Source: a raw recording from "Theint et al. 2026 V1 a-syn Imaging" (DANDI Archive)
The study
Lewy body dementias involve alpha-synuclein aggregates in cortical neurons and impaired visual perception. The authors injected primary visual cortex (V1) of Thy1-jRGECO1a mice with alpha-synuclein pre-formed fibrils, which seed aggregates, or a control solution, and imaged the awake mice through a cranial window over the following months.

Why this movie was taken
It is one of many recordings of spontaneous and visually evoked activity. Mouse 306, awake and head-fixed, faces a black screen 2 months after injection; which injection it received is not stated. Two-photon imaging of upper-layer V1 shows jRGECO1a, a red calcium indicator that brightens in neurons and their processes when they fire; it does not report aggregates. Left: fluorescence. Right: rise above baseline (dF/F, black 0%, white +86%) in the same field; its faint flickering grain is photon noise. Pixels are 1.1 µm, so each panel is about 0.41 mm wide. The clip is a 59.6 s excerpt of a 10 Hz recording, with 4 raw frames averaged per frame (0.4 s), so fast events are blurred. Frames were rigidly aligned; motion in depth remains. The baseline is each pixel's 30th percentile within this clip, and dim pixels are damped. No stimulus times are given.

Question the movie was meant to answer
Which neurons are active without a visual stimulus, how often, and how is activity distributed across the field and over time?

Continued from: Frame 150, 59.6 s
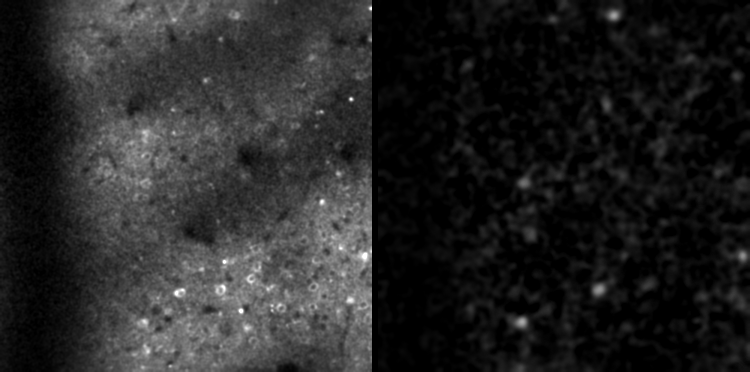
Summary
In awake V1, pyramidal neurons fire sparsely when recurrent, arousal-related or local input brings them to threshold; spikes admit calcium, jRGECO1a brightens, and clearance dims it. In Thy1-jRGECO1a mice that dimming is fast, with a half-time of 0.11-0.18 s in V1 (PMC6181368), so flashes lasting one frame are expected and longer rises imply repeated spikes. Across this minute, small, changing groups were active between near-silent lulls (0.8, 9.6-10.0, 27.2-27.6, 43.2, 48.0, 49.6 and 55.2 s; deepest at 30.4 s). The touching pair's upper ring responded most often, with strong peaks at 11.2, 22.4, 23.6, 42.4, 46.0 and 56.4 s, often with its neighbour and never with its touching partner. From 33.2 to 38.4 s a different, scattered group, including an upper-edge body and a soma beside the dark margin, was active on and off together while the upper ring was almost quiet. Neuropil rose broadly at 3.6, 10.8, 16.4, 22.4, 24.0, 30.0, 31.2, 44.0, 50.0 and 57.2 s, by about 5-15%, probably through shared input. At 18.8 s the rise was confined mainly to tissue near the dark margin and the vessel shadow. Resting landmarks stayed put throughout.

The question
Largely, though spike rates are not resolved. Without an evident stimulus, about nine soma-sized spots were raised in a typical 0.4 s frame (range 0-23, most at 18.8 and 10.8 s), most often in the cell-rich and far-side tissue, where signal is also best. Counting rises more than 20% above surrounding tissue, the upper ring had about 18 onsets in the minute, its neighbour 13, a far-edge soma 15 and the solid body below the brightest soma 11; several others had two to seven, and the lower ring none. Synchrony was intermittent: broad recruitment at 10.8, 30.0 and 44.0 s lasted about a second or less, and the pulse at 50.0 s one frame. Limits remain: frames average 0.4 s, shadows hide dim cells, small depth changes cannot be excluded for single cells, and the black screen does not confirm stimulus timing. Nothing here identifies the injection or an effect of alpha-synuclein.

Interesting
1. The upper ring and its neighbour rose together more than expected from time-shifted traces (r = 0.45), with a thin process between them brightening too, while the ring's touching partner stayed flat. This could reflect a local subnetwork with cell-specific drive. High confidence for repetition, moderate for co-activity, low for connectivity. Longer imaging, then targeted photostimulation, would test it.

2. Neuropil rose and fell across the whole field within one frame (silence at 30.4 s, pulse at 50.0 s) while compact bodies and vessels held steady. Coherent neuropil fluctuations are known in V1 (PMC5519560). High confidence that the tissue did not shift grossly, moderate that the signal is shared synaptic or axonal input, low for arousal or movement as its cause. Pupil, whisker and running records would test that.

3. The brightest soma and a compact spot in the far-side shadow stayed bright all minute without strong rises. jRGECO1a is known to accumulate in lysosomes, where bright puncta overlap LAMP-1 (PMC4846379), so the spot may be stored indicator; the soma may have high expression or resting calcium. Low confidence. LAMP-1 and phospho-synuclein staining in registered tissue, with lifetime calcium imaging, would help.

